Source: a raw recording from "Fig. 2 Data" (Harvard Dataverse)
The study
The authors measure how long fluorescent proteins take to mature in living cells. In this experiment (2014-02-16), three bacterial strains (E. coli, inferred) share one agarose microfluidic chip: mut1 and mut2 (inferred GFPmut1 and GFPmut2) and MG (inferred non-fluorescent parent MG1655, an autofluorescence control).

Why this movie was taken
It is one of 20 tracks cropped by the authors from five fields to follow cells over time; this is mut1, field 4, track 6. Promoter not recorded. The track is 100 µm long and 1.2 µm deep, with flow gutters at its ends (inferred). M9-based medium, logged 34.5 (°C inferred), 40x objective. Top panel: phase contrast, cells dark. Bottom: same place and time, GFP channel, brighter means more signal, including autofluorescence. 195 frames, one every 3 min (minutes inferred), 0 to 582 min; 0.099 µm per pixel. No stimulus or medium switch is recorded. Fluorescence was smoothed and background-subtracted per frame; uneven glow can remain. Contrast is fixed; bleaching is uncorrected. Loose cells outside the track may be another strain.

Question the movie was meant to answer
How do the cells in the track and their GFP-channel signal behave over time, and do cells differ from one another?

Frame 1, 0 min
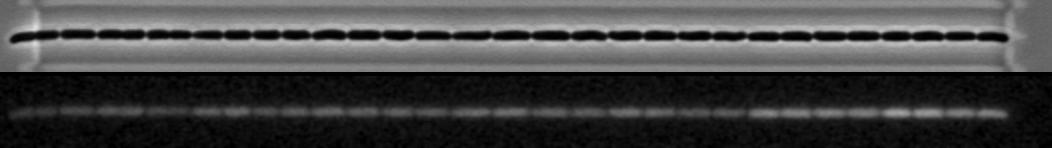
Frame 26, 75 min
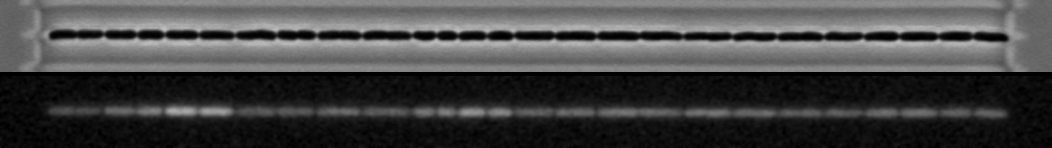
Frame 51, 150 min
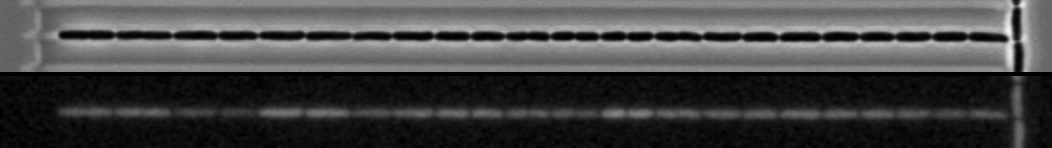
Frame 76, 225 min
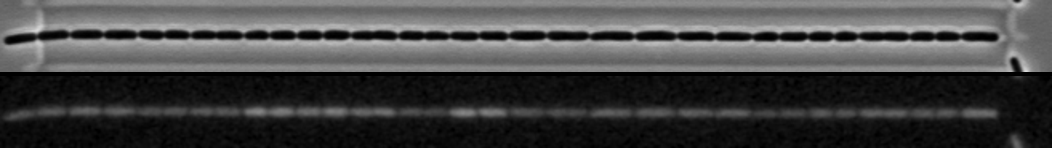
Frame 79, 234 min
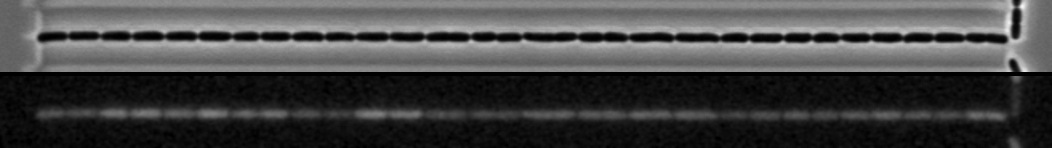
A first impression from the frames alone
GFP memory decays almost at the dilution limit, with extra memory only at the shortest lag. The summary gives ancestor correlations of 0.68, 0.29 and 0.17 at 30, 60 and 90 min. For a stable protein made with fast, memoryless noise and diluted with a doubling time near 33 min, established theory predicts about 2^(-t/33), or roughly 0.53, 0.28 and 0.15. The two longer lags match that limit, while the 30 min value lies above it. Inference: no slow, multi-generation regulatory memory is needed to explain the bright families. Brief bursts smoothed by dilution would do, and the shoulder at short lag could come from burst duration, division timing or chromophore maturation. That would make steady-state fluctuations carry some maturation information without blocking translation, although one track cannot separate these causes.

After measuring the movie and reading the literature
GFP brightness outlasts dilution in growing bacteria
In five of five tracks of growing GFP bacteria, brightness is remembered longer than growth dilution alone allows, and newly appearing brightness is smoothed over a longer time in three mut1 tracks than in two mut2 tracks, perhaps because the mut1 GFP takes longer to become fluorescent.

Cells grow in single file, so the track is a readable family tree. I segmented and linked every cell; using fluorescence changed essentially no parent, and the doubling time is 33.3 min.

If GFP appeared in memoryless bursts and were lost only by dilution, resemblance to the ancestor on this tree would be 0.52 at 30 min and 0.27 at 60 min; the cells show 0.74 and 0.45. The excess is present in 5 of 5 GFP tracks. It is not limited to the shortest lag: in mut1 it lasts to about 45-60 min. The reader's 60 min match depended on detrending. The theory also needs repair, because one smoothing stage raises all later lags instead of adding a shoulder that vanishes.

Removing dilution gives the new fluorescence appearing in each 3 min step. Its memory decays with tau = 19.7 min (17.1-23.0) in three mut1 tracks. In two mut2 tracks it decays with 5.3 min (3.6-7.6) over a slow tail, or 8.2 min (5.3-15.0) as a single exponential. A fit-free ratio orders all 3 mut1 tracks (0.60-0.74) above both mut2 tracks (0.19, 0.33), at nearly equal growth. The one non-fluorescent control adds negligible covariance. Unrelated neighbours in mut1 share nothing while recent sisters do, so blur is unlikely. No recurrence appears at one cell cycle.

A delay before dilution is thus well supported. That the delay is chromophore maturation, longer in mut1, is the likeliest cause but untested here: promoters and constructs are unrecorded, and bleaching and clipping were not measured.

Several results count against the simple model. The concentration curves do not separate the strains: mut2 is as high as mut1 at 30 min, and tau = 20 fits mut2 better than tau = 6, which can be reconciled only by adding slow memory in mut2. Tau = 20 overshoots pooled mut1, with about 15 min better in two tracks. One mut2 track alone is consistent with 4-23 min. Sisters share production longer than predicted. With five tracks, the best permutation p is 0.1. So 'no slow memory needed' holds for the three mut1 tracks but not clearly for mut2.

The source paper could not be opened. Its Fig. 2 data hold exactly this contrast, so the authors may already show it. The nearest paper I opened, PMC8938947, states that slow maturation limits observed dynamics. What may be new is only reading the difference from steady-state lineages.

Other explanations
1. Dilution plus memoryless noise only: rejected, z = 7-11 at 3-15 min in pooled mut1. Probability <0.02.
2. Burst duration, mRNA lifetime or upstream regulator: can produce the excess in either strain; explains the strain difference only if promoters or constructs differ, which is unrecorded and untested. 0.15 as main cause of the difference.
3. Division timing or cell-cycle-periodic production: predicts a recurrence near 33 min in u; none seen in mut1 lags 10-13. 0.03.
4. Optical blur or uneven glow: fluorescence drops to 2.8 counts about 5 px (0.5 um) past a free end (one clean end). Adjacent cells without a common ancestor in 48 min share no time-shifted increments in 3 of 3 mut1 tracks (-0.03 to 0.06), while recent sisters do. One of two mut2 tracks keeps 0.20. Unlikely for mut1.
5. Founder or finite-lineage bias: built into the tree-matched null.
6. Slow multi-generation memory: not needed for mut1 (z = 0.9 at 90 min). Not excluded in mut2 (0.33 at 90 min; z = 4.4 against dilution, 2.5 against tau = 6); drift or few founders could also cause it.
7. Reader's logic: one smoothing stage raises all later lags by a factor that grows to a plateau; it does not give a shoulder that returns to the unscaled dilution curve at 60 min.

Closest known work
Nearest opened: PMC8938947 (opened), yeast maturation without translation inhibitors, by optogenetic induction. Same: maturation limits dynamics, immature protein is diluted by growth. Differs: induced expression, yeast, no steady-state lineage fluctuations. It cites Dong & McMillen 2008 on maturation and expression noise, and Wang, Errede & Elston 2008 (PMC2257896, not openable).
PMC5765880 (source, not openable). Its synthesis-shutdown assay is named in PMC12002091 (opened).
PMC7224485 (not opened, abstract): maturation as a rate-dependent filter of extrinsic noise in mammalian cells; same principle.
PMC4750204 (opened): E. coli, dilution buffers production fluctuations; no maturation comparison in passages read.
PMC10359894 (opened): linear E. coli microcolonies, lineage memory of the mar promoter with a fast YFP; attributes memory to promoter state.
PMC12172483 (opened): E. coli reporter auto- and cross-correlation; no maturation comparison in passages read.
Left as possibly new: the lineage-increment comparison of two GFP variants in E. coli, unless the unread source shows it.

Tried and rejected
Same-frame sister covariance is contaminated by frame-common noise; replaced by a time-shifted version. Concentration autocorrelation does not separate the strains. Single-exponential fit of FOV003-003 is unstable. An incorrect id opened nothing. Searches found no paper reading GFP maturation from E. coli lineage autocorrelation; absence from these searches is weak evidence. Data handling: gamma was inverted from 8-bit frames; the deposit applies spatial smoothing (0.8 native px) and per-frame background subtraction but no recorded temporal averaging, so these should not create minutes-long memory that differs by strain. Shared frame background was tested by demeaning. Tracks are the authors' crops, so selection is unknown. Clipping of bright mut2 cells at 125 counts and bleaching were not tested.

